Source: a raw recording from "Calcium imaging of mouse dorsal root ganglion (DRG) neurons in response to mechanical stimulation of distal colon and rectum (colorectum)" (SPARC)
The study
The authors keep mouse colorectum, spinal nerves and DRGs (T12 to S1) connected ex vivo in 32–34°C Krebs solution, stimulate the colorectum mechanically and chemically, and image DRG neurons to characterise colorectal afferents and locate them.

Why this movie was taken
It is one of many recordings collected to find which neurons in each ganglion respond to colorectal stimuli; it was not chosen for what it shows. It films an L2 ganglion (male, 20 weeks, zymosan group, not explained in the record). VGLUT2 sensory neurons express GCaMP6f (brighter when calcium rises). Only a small share of a ganglion's neurons serve the colon. The stimulus, read from the file name, is probably graded distension (15 to 60 mmHg); onset times are not recorded. Top: widefield fluorescence, reduced in size. Bottom: same field, aligned, each spot's rise over baseline relative to its surroundings (black none, white 4%), lightly smoothed; it hides field-wide changes, and focus shifts, movement or debris can light it up. Rings or crescents there during shifts are probably dust. 175 frames, 0–34.8 s, one kept in 12, so brief events can be missed; the record's frame rate does not fit this file. Scale unknown.

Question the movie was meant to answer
Does calcium change in any neurons of this ganglion during the recording, and if so, where and when?

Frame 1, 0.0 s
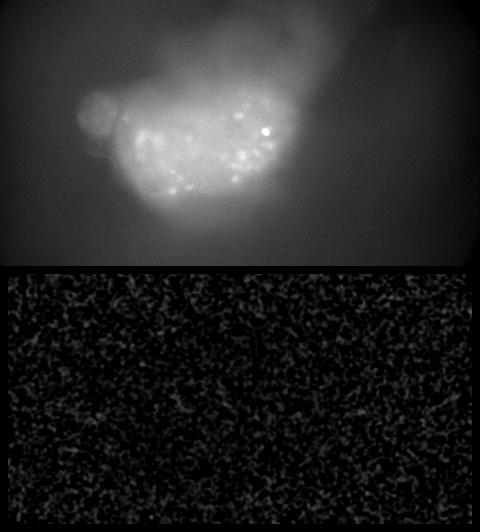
This L2 dorsal root ganglion holds the cell bodies of sensory neurons, each with one axon that splits toward the periphery and the spinal cord. A few may reach the colorectum, where stretch of the wall opens mechanically gated channels in their endings, though in mice colonic afferents are mainly placed in T10 to L1 and L5 to S1 ganglia [PMC12401814], so L2 may hold few or none. The resulting spikes travel up the nerve and, in sensory neurons generally, invade the soma and open voltage-gated calcium channels; GCaMP6f then brightens within a fraction of a second and fades more slowly as calcium is pumped out. Distension of the still-connected bowel should therefore pick out colonic afferents as isolated somata that light up, and cells recruited only at higher pressure would have higher thresholds.

For now the ganglion shows no clear localized activity. Individual somata stand out in clusters near its margins, above a haze from out-of-focus neurons and axons, and a paler trunk, probably nerve or root, leaves one end. One soma is far brighter than its neighbours, but resting brightness mixes reporter level, depth and calcium, so it could be a strong expresser or a damaged, calcium-loaded cell rather than a firing one. The relative-rise map is very noisy in this first frame, inside and outside the ganglion alike. Two thin curved streaks barely emerge over mid-ganglion, but nothing fills a soma clearly enough to count.

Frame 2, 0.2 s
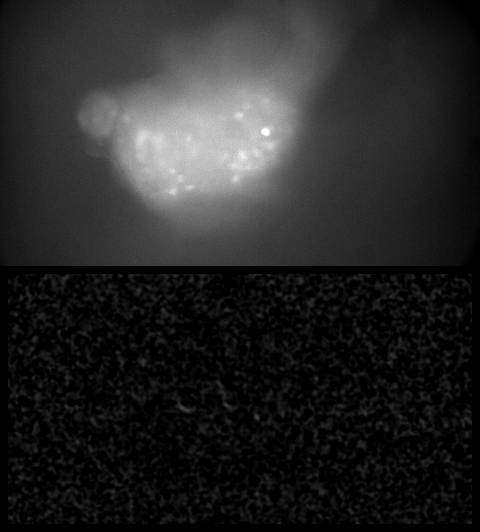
One neuron may carry a little extra calcium as the recording opens. A compact dot lies over a small soma in the cluster beside the very bright cell, and it is the brightest filled spot in the relative-rise map, above anything over empty bath. Calcium entering through the membrane spreads through the cytoplasm, so a soma that had just fired should look like this. No rise is seen, however, so any burst came before the recording, and two frames cannot separate calcium from a fixed offset. Fading in place would favour calcium.

The two curved streaks over mid-ganglion are clearer now that the noise has dropped. They stay thin instead of filling a soma, and so fit a cell edge or dust lying slightly off its usual alignment better than spiking.

The other clustered somata keep their brightness, and the very bright one is unchanged, though the display clips its centre and would hide a small rise. The remaining in-focus neurons are silent or firing too little to detect, and the bowel may not yet be distended.

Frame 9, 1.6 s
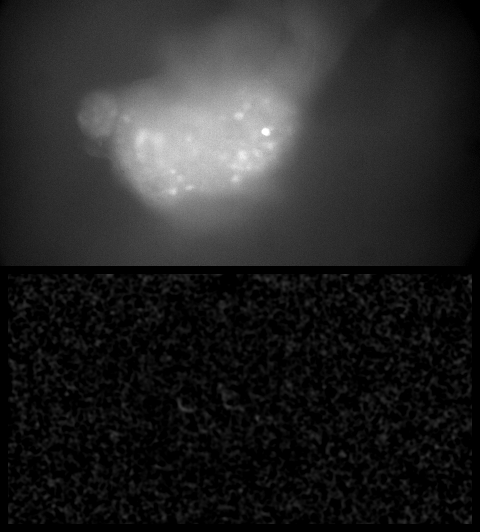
The small soma beside the very bright cell keeps its weak signal and begins to lose it. Its dot in the relative-rise map stays filled at the same place until about 1 s, when it is roughly 1% above the surroundings, and is slightly weaker by 1.6 s. The ganglion does not move over this time, so a changing position cannot easily explain the fading. Residual calcium being cleared after spikes that ended before the recording is a reasonable reading, but the signal is small, the rise was not filmed, and nothing ties it to bowel stretch.

The two crescents over mid-ganglion stay thin and only flicker in strength. With the tissue still, they probably mark a fixed offset between tissue and dust on the optics, not ongoing movement and not calcium entry.

The remaining clustered neurons and the very bright soma hold their brightness, so no other neuron is detectably active. Whether the bowel is already distended cannot be told.

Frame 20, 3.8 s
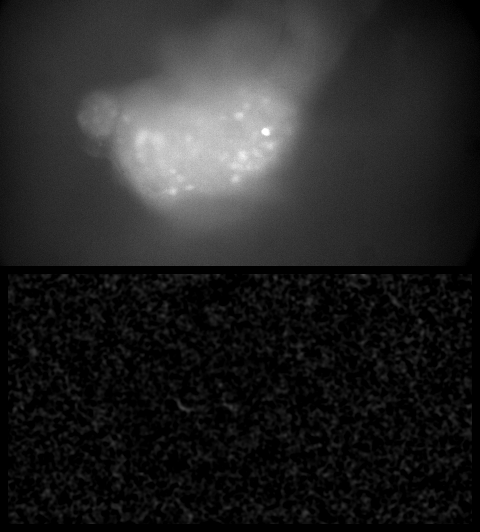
The small soma beside the very bright cell finishes losing its signal. Its dot weakens step by step after 1.6 s and sinks into the noise by about 3 s, while the ganglion stays still. A gradual fade at one filled soma, without displacement, is how GCaMP6f should look as a neuron pumps out calcium left by spikes fired before filming began. The evidence remains thin, because the signal was only about 1% and its onset is missing, but noise or movement explains the orderly decline less well.

The two mid-ganglion crescents stay thin and do not fade with the dot, so they still fit dust lying slightly out of line with the tissue.

No new neuron rises between 1.6 and 3.8 s; the clustered somata keep their brightness. If the fading cell did fire, it stopped without repeating, which fits a brief spontaneous burst or an unseen earlier stimulus equally well. Other colonic afferents are either silent, absent from this field or firing too sparsely to lift somatic GCaMP6f.

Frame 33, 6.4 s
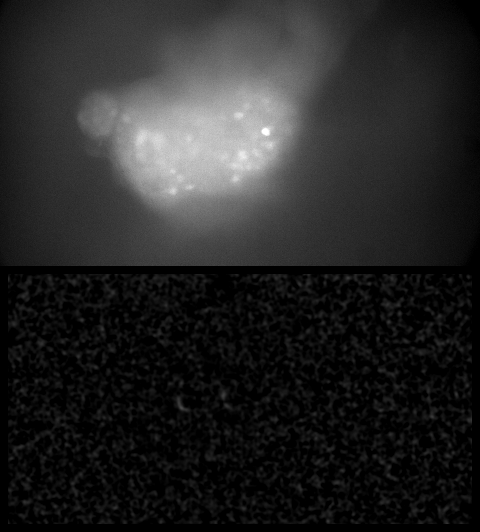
The ganglion's neurons stay quiet from 3.8 to 6.4 s, but the tissue itself starts to move. The clustered somata and the very bright one keep their brightness, no soma-sized spot rises above the noise of the relative-rise map, and the small soma beside the bright one does not signal again.

The ganglion holds still until about 5.5 s and then begins to slide, by a few percent of a soma's width at 6.4 s. Over the same second the two mid-ganglion crescents turn from lying nearly flat to standing more upright. Calcium entering a soma would brighten the same cell body in place, whereas an edge that changes its lit side fits tissue shifting past dust. A tug through the attached nerve as the bowel fills is one possible cause; other recordings of this ganglion also begin to move about 5 to 6 s in, so a stimulus may have started. Bath flow could do the same, and movement alone does not show that any afferent fired.

Strong ongoing firing in the in-focus neurons is unlikely, though sparse spikes or brief events between the kept frames could still be missed.

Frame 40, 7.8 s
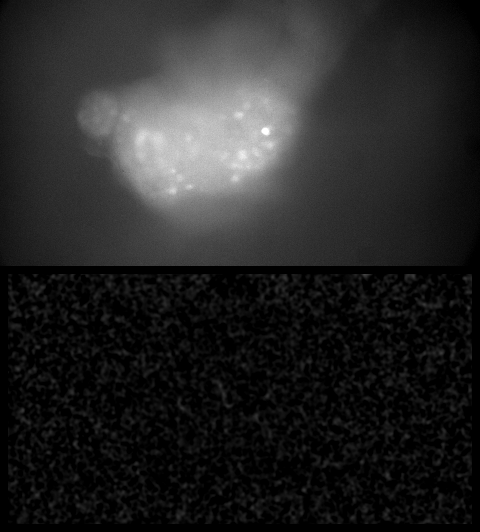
The ganglion's neurons remain quiet from 6.4 to 7.8 s while the tissue keeps sliding in the direction it took before. No convincing soma-sized spot rises above the noise of the relative-rise map, either in the marginal clusters or at the very bright soma.

The two mid-ganglion crescents stay thin, and the one farther from the bright soma is faint by 7.8 s. A soma clearing a calcium load would dim as a filled cell body after an earlier peak, and neither crescent ever filled in. Their change therefore fits a new alignment between the moving tissue and fixed dust, not neurons recovering from a burst. The ganglion is not returning to where it lay at the start, so whatever pulls it is still acting.

Any in-focus colonic afferents are still below the firing that somatic GCaMP6f can reveal here. That would be expected before distension or below their pressure thresholds, but also if this field holds few or no colonic neurons, and the silence cannot choose among these.

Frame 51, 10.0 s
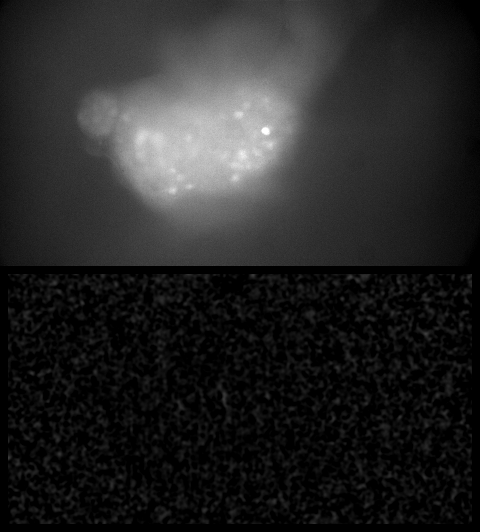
No neuron in the ganglion shows a convincing calcium response between 7.8 and 10.0 s. The nearest to one is a faint, small dot at the edge of the very bright soma, which appears in the relative-rise map from about 8 s, is clearest near 9.2 s and is weaker at 10.0 s. A brief burst could give a small rise like this, but the dot does not fill the soma and lacks the quick rise and slower decay of GCaMP6f.

Movement is more likely. The ganglion goes on sliding slowly through this interval while its focus stays steady, and the thin mid-ganglion crescents remain. A very bright cell against dim surroundings turns even a small shift into an apparent rise. Its centre is also clipped in the direct image, so its steady look there neither supports nor excludes a calcium change.

The remaining somata stay flat, so there is still no sign that distension is recruiting colonic afferents here. The same signal in tissue that had stopped moving, followed by a decay, would make real firing more plausible.

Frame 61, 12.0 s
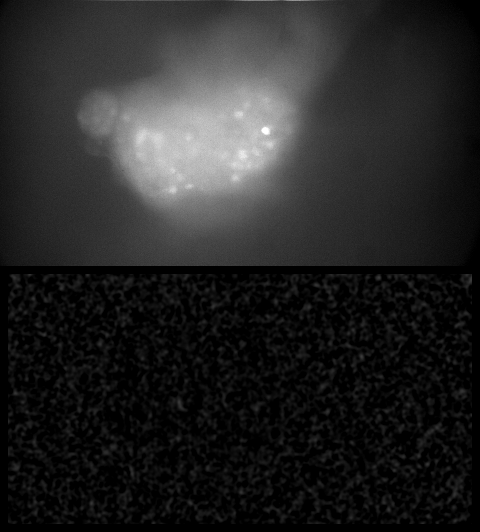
The ganglion's neurons show no convincing calcium response from 10.0 to 12.0 s. The faint signal at the very bright soma continues to about 10.8 s, when it looks like a short streak across one edge of the cell, and is gone by about 11.2 s. Calcium would fill the cytoplasm, so an edge streak that outlasts two or three seconds and then vanishes without a decay favours movement, and the tissue is still sliding slowly.

The mid-ganglion crescents weaken but do not disappear; the one farther from the bright soma is still plain at 12.0 s, and neither fills in. A weak streak at 12.0 s lies outside the ganglion, where there are no neurons to produce it. None of the clustered somata gains a soma-sized rise, and their sharpness does not change, so there is neither a response nor a focus shift to explain.

No colonic afferent has been detectably recruited in 12 s. Low-rate firing could still go unseen, and whether pressure has begun to rise is unknown.

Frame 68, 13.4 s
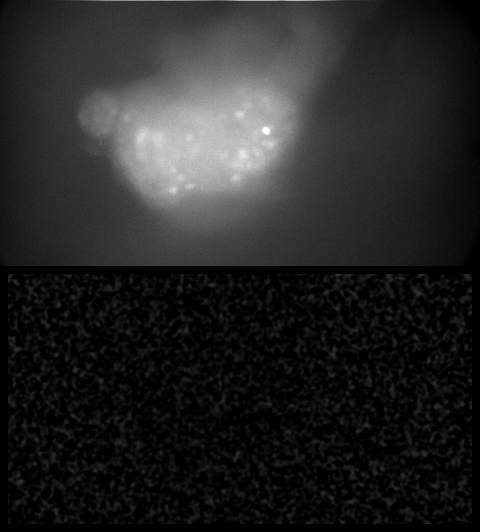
The ganglion's neurons remain silent from 12.0 to 13.4 s, although the tissue makes a distinct sideways step between about 12.2 and 13 s, by roughly a twentieth of a soma's width. The clustered somata keep their brightness, and no soma-sized rise stands above the noise of the relative-rise map.

The remaining mid-ganglion crescent fades as the tissue steps, probably because this new position lies close to the one the map treats as baseline, so dust no longer shows as a rise. The loss of the crescents therefore does not mean the tissue is at rest. It does leave the map about equally noisy over neurons and over empty bath, where a weak response would be easier to see, and still no neuron emerges.

A step this abrupt could be a pull transmitted along the nerve when bowel pressure changes, but that is a guess. If so, it recruited no visible afferent. Sustained firing in the in-focus somata is unlikely, although isolated spikes or activity in deeper, blurred cells would escape detection.

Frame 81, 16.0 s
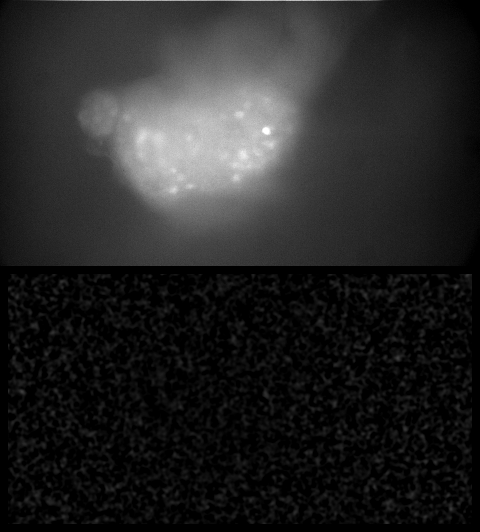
The ganglion's neurons show no convincing calcium response from 13.4 to 16.0 s. The one place worth watching is again the edge of the very bright soma, where a faint dot appears in the relative-rise map near 14.4 s, is clearest at 14.8 s and lingers as a weak, thin streak to 16.0 s. The mid-ganglion crescents are nearly absent, but the ganglion is still easing sideways after its last step, so this is not yet a repeat in resting tissue.

It is poor evidence of firing. Spots just as bright appear at 16.0 s outside the ganglion, where there are no neurons, and the signal neither fills the soma nor shows a clear rise and decay. Focus is unchanged, so a small displacement at the edge of this very bright, clipped cell is the likelier cause; absent crescents do not exclude that.

No other soma emerges, so recruitment of colonic afferents remains undetected.

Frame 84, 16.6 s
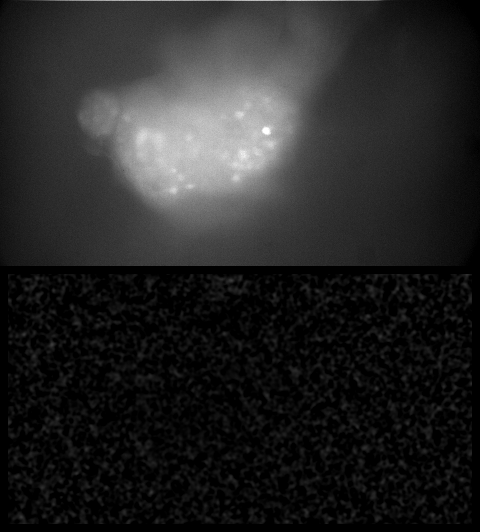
The ganglion's neurons show no new calcium response from 16.0 to 16.6 s. The weak streak at the very bright soma stays thin throughout, only slightly fainter at 16.6 s, and never fills the cell body.

GCaMP6f reporting a burst would light the whole soma and then fade. A thin signal that simply holds while the tissue lies almost still fits a cell edge resting slightly off its baseline position. Focus does not explain it, because the clustered somata are as sharp as before and the bright one is no broader.

Faint, diffuse patches over the ganglion and near the trunk at 16.6 s are barely above noise and match no single soma. Recruitment of colonic afferents is still undetected.

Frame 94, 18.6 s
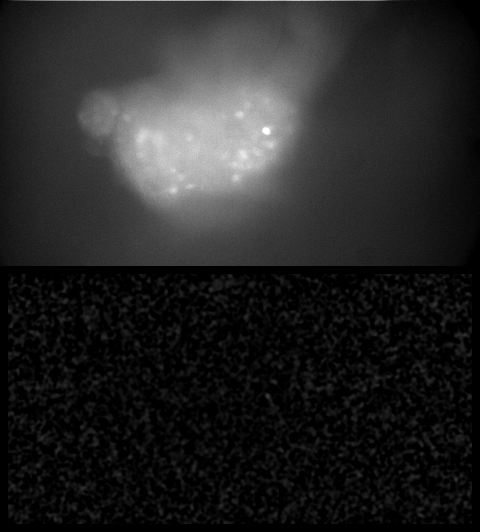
The ganglion's neurons still show no convincing calcium response from 16.6 to 18.6 s, but the very bright soma remains a weak candidate. Its faint dot holds at the same place in the relative-rise map from 17.0 s to 18.6 s, with a thin tail running off the cell by the end.

The persistence at one spot makes pure noise unlikely, and the ganglion is nearly motionless until about 18.4 s. Low-rate firing could hold somatic calcium slightly raised, but the signal has no fast rise or decay, it sits at the cell's edge, and its tail extends beyond the soma, where that cell's cytoplasmic calcium would not spread. An edge resting slightly off its baseline position would also give a steady signal and remains more likely. The tissue starts another sideways step as the interval ends, which offers a test: a displaced edge should change with it, whereas somatic calcium should not.

No other soma rises clearly above noise, so there is no sign of several afferents being recruited together by distension.

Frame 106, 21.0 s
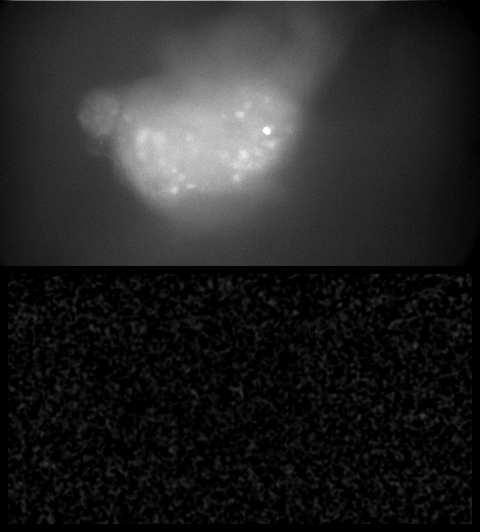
The very bright soma now drops out as a candidate for firing. Between about 18.5 and 19.2 s the ganglion steps sideways by roughly a twentieth of a soma's width, and the cell's faint dot vanishes with that step. Somatic calcium would not be cleared in such strict time with a movement, so the signal was almost certainly a displaced edge.

A different neuron begins to matter. A soma in the marginal cluster on the far side of the ganglion gains a very weak signal from about 19 to 20 s, near half a percent above its surroundings by 21.0 s, while comparably bright neighbours stay flat. It follows the step, so displacement could be part of it, and in single frames it hardly clears the noise. Firing there is only a possibility.

A thin, hooked streak also appears, toward mid-ganglion from the bright soma. It lies on the opposite rim of the ring that the nearer crescent outlined earlier, as expected when the tissue moves past the same dust. Nothing yet shows that distension has recruited an afferent.

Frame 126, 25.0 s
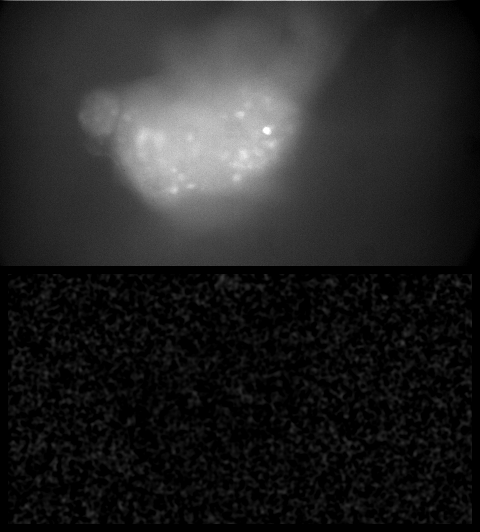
The soma in the far marginal cluster keeps the ganglion's only candidate calcium signal from 21.0 to 25.0 s, and it does not grow. The spot is strongest around 21.4 to 22.2 s, then wavers and sinks to about noise by 25.0 s, while similar somata nearby stay level. A short bout of low-rate spikes followed by clearance could do this, but at about half a percent the signal is too small to show a clear rise and decay.

The tissue has almost stopped moving by 22 s, and its sharpness is unchanged, so any later change at this cell will be harder to blame on displacement or focus. The hooked streak between mid-ganglion and the very bright soma persists weakly, as a fixed offset from dust would, and never fills a cell body. The very bright soma's dot does not return.

Bowel stretch strong enough to drive in-focus colonic afferents should raise somatic calcium for longer than the gaps between these frames. Strong recruitment is therefore unlikely here, though sparse spikes or responses in deeper, blurred neurons could be missed.

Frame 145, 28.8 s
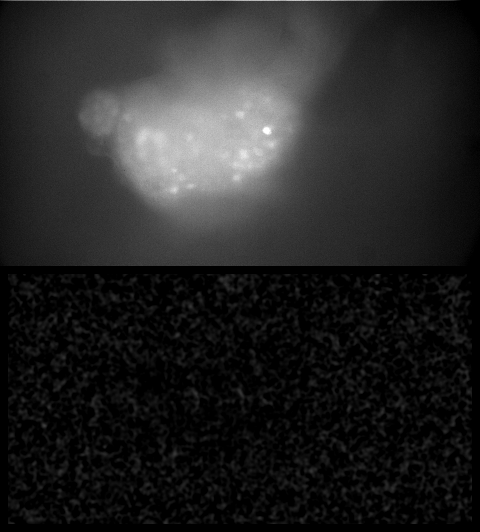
One neuron now shows a small rise that movement does not readily explain. The soma in the far marginal cluster brightens between about 25.4 and 26.4 s and then stays raised, at roughly 0.7 to 0.9% above its surroundings, to 28.8 s. The ganglion lies still and in steady focus over this time, and somata of similar brightness around it stay flat, so calcium entering this one cell is the better reading. A signal that rises over a second and then holds would need repeated low-rate spikes rather than one burst, because GCaMP6f would otherwise decay.

The change is weak enough that single frames of the relative-rise map barely show it. The two thin streaks over mid-ganglion persist without filling a cell body, as fixed offsets from dust. The very bright soma and the other clusters show no soma-sized rise.

One weakly active neuron is not group recruitment. Whether it is a colonic afferent crossing its threshold or a cell firing spontaneously cannot be told without the pressure timing, and deeper cells remain untested.

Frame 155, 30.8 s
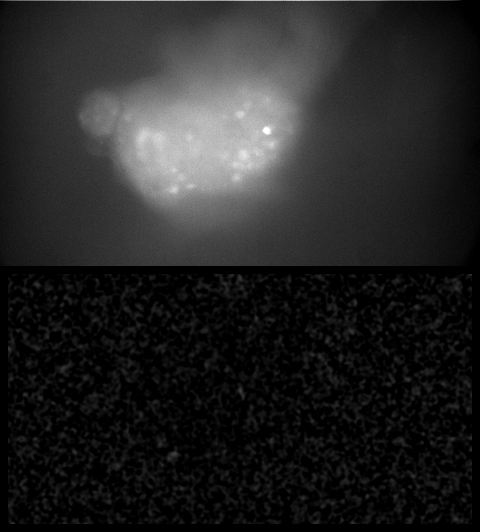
The soma in the far marginal cluster stays active-looking and strengthens. Its spot in the relative-rise map is present through most of 28.8 to 30.4 s and becomes clearer, compact and about soma-sized by 30.6 to 30.8 s. Unlike the crescents and streaks it is filled, as expected when calcium entering during spikes spreads through the cytoplasm and GCaMP6f reports it.

The rise is slow and only about 1%, so it resembles low-rate firing that keeps calcium slightly ahead of clearance, not a strong burst. The ganglion is not moving and its somata keep their sharpness, so neither displacement nor focus is a ready alternative. The brightest part lies toward one side of the soma, which leaves room for a second neuron partly hidden beneath it.

The thin mid-ganglion streak flickers without filling a cell. The very bright soma and the other clustered neurons stay flat, so even if this response is real, no group of afferents is being recruited.

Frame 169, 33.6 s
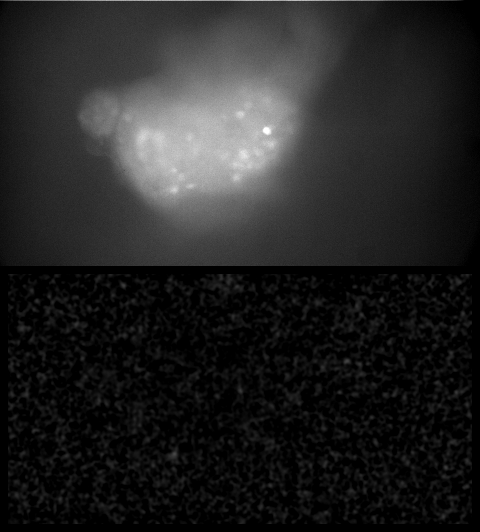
The candidate neuron in the far marginal cluster reaches its strongest signal of the interval. Its spot eases slightly at 31.2 to 32.0 s without disappearing, climbs again from 32.2 s and peaks near 33.0 s at about 1.2 to 1.5% above its surroundings, then begins to weaken by 33.6 s, always over the same soma.

Calcium entry is the better explanation. The tissue has lain still for ten seconds, its focus is steady, and neighbouring somata show no matching change. The light from this soma above the haze is about 6% higher than in the opening seconds, while most comparably bright somata have lost a few percent, probably to fading. Repeated low-rate spikes with a little extra firing after 32 s would fit the slow, stepped climb; a single burst would have shown a sharper rise and then only decline. The haze dilutes the signal, so the true change in the cell is probably larger than it looks.

The thin mid-ganglion streak lingers as a fixed offset. The very bright soma and the other clusters stay flat, giving no sign of a group of afferents recruited by distension.

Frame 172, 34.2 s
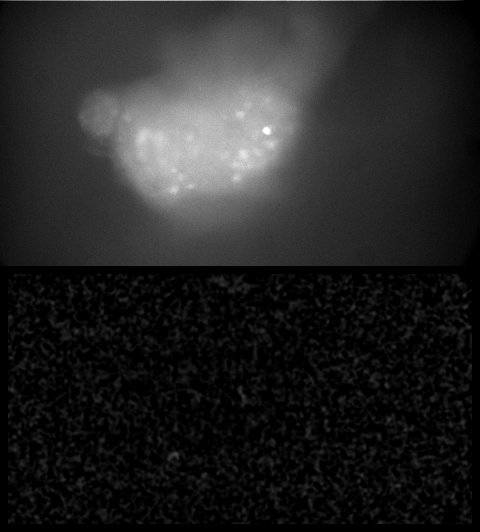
The candidate neuron in the far marginal cluster keeps its signal and is probably starting to lose it. The spot stays over the same soma through 34.0 s, a little weaker than at 33.6 s, with no abrupt change. A slow decline after a peak is what GCaMP6f would show as firing eases and calcium is pumped out, though a fall this small over half a second is close to noise.

At 34.2 s the compact spot opens into a small arch along part of the cell's outline. GCaMP6f can be sparse in the nucleus, so real calcium could leave a ring of bright cytoplasm, but at this signal level one frame of noise can also break up a filled spot. The ganglion does not move or change focus here, so the arch is not good evidence of displacement.

The thin mid-ganglion streak persists, and the very bright soma and the other clusters stay flat. With the recording nearly over, one neuron at most shows a weak rise and no group of afferents has been visibly recruited, whether or not the bowel was distended.

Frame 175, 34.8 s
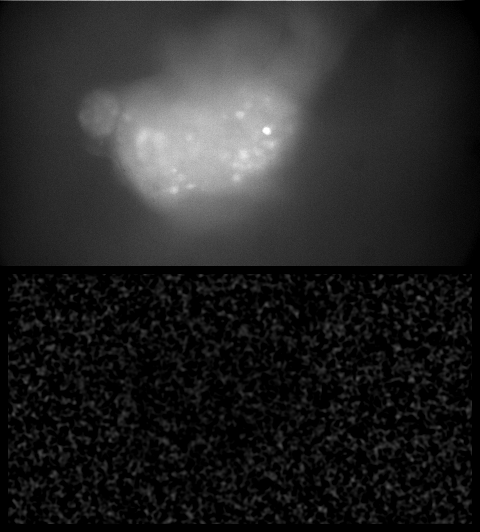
The ganglion ends the recording with one weakly active-looking neuron and no wider response. The soma in the far marginal cluster keeps a small spot at 34.4 and 34.6 s, weaker than before. At 34.8 s the spot is hard to see because the relative-rise map becomes noisier everywhere, including over empty bath, yet the soma itself is still nearly 1% above its surroundings in the direct image. The signal is easing, not lost, which fits calcium being cleared slowly or firing that is slackening. The arch at 34.2 s closed back to a spot almost at once, so its shape was probably noise.

This cell's slow rise took place in still, focused tissue and spared its neighbours, so low-rate firing is more likely than displacement. What drove it is unknown.

Over 34.8 s, the other in-focus somata show no strong or shared activation. Colonic afferents may be scarce here, below threshold or never stretched; deeper cells and sparse spikes remain untested.

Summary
This L2 ganglion holds sensory neuron cell bodies, a few of which may serve the colorectum. Stretch of the bowel wall should open mechanically gated channels in their endings. Spikes that reach the soma then admit calcium, so GCaMP6f brightens quickly and fades more slowly.

In this movie most in-focus neurons stayed quiet for 34.8 s. A small soma beside the very bright one opened with a signal of about 1% that faded by about 3 s, while the tissue was still, as calcium left from earlier spikes would. The ganglion then slid from about 5.5 s and stepped sideways near 12.2–13 and 18.5–19.2 s. Thin crescents over mid-ganglion came, turned and reappeared on the opposite rim with these shifts, as fixed dust would. The very bright soma's faint edge signal, near 8–11 and 14.4–18.8 s, vanished with the last step, so it was almost certainly displacement. After about 22 s the tissue lay still. One soma in the far marginal cluster, faintly raised from about 20 s, then rose near 26 s and again after 32 s, peaked near 33 s at about 1.2–1.5%, and eased. No group of neurons became active together.

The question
Probably in two neurons, both weakly: the small soma beside the bright one at 0–3 s, with its rise unseen, and the far marginal soma from about 26 s, clearest near 33 s. For the second, movement and focus are poor explanations, because the tissue was still, sharpness was steady and similar neighbours stayed flat; its signal before 25 s is uncertain. A hidden neuron beneath it could be the source. The movie argues against strong or shared activation of in-focus somata: an L6 ganglion filmed during distension in the same dataset shows many somata rising by several percent. Sparse spikes, brief events between kept frames, field-wide changes and deeper cells remain untested, and a rise in the very bright soma could be hidden because the display clips it. Without pressure timing, neither signal can be tied to distension, and silence cannot show that the other neurons are insensitive to it. Few responders would not be surprising, since mouse colorectal afferents are mainly placed in T10–L1 and L5–S1 ganglia [PMC12401814].

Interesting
1. The far marginal soma rises slowly over many seconds, not in sharp transients. Low-rate firing, spontaneous or evoked, could do this, as could a slow calcium change without spikes. I am fairly confident the rise is real and not confident of its cause. Full-rate traces aligned to pressure and repeat trials at the same focal depth would test it, as would blocking spikes, though tetrodotoxin-resistant sodium channels in some afferents could complicate that.

2. The tissue moves at about 5.5, 12.2 and 18.5 s, roughly evenly spaced, and another distension recording of this ganglion steps near 12, 18 and 24.7 s. This group's published protocol raises pressure in 5 s steps of 15, 30, 45 and 60 mmHg [PMC6513768]. The steps may therefore be pressure changes tugging the nerve, with the labelled times somewhat stretched. This is a guess; a pressure trace would settle it, and would show whether the marginal soma's rises near 26 and 32 s follow later steps.

3. One soma stays far brighter than its neighbours throughout. It could express more reporter, lie shallower, or be injured and calcium-loaded. The brightness is certain, the cause is not. A calcium-independent co-reporter, a dead-cell dye and a final depolarisation with high potassium would separate these.

4. Visible somata cluster near the ganglion's margins, around a hazier middle. In DRGs generally, cell bodies often lie peripherally and axons run centrally, but a curved surface leaving the middle out of focus could look the same. I am moderately sure of the pattern, not its cause. A focal stack or cleared, neuron-stained ganglion would show which, and how many neurons this movie missed.

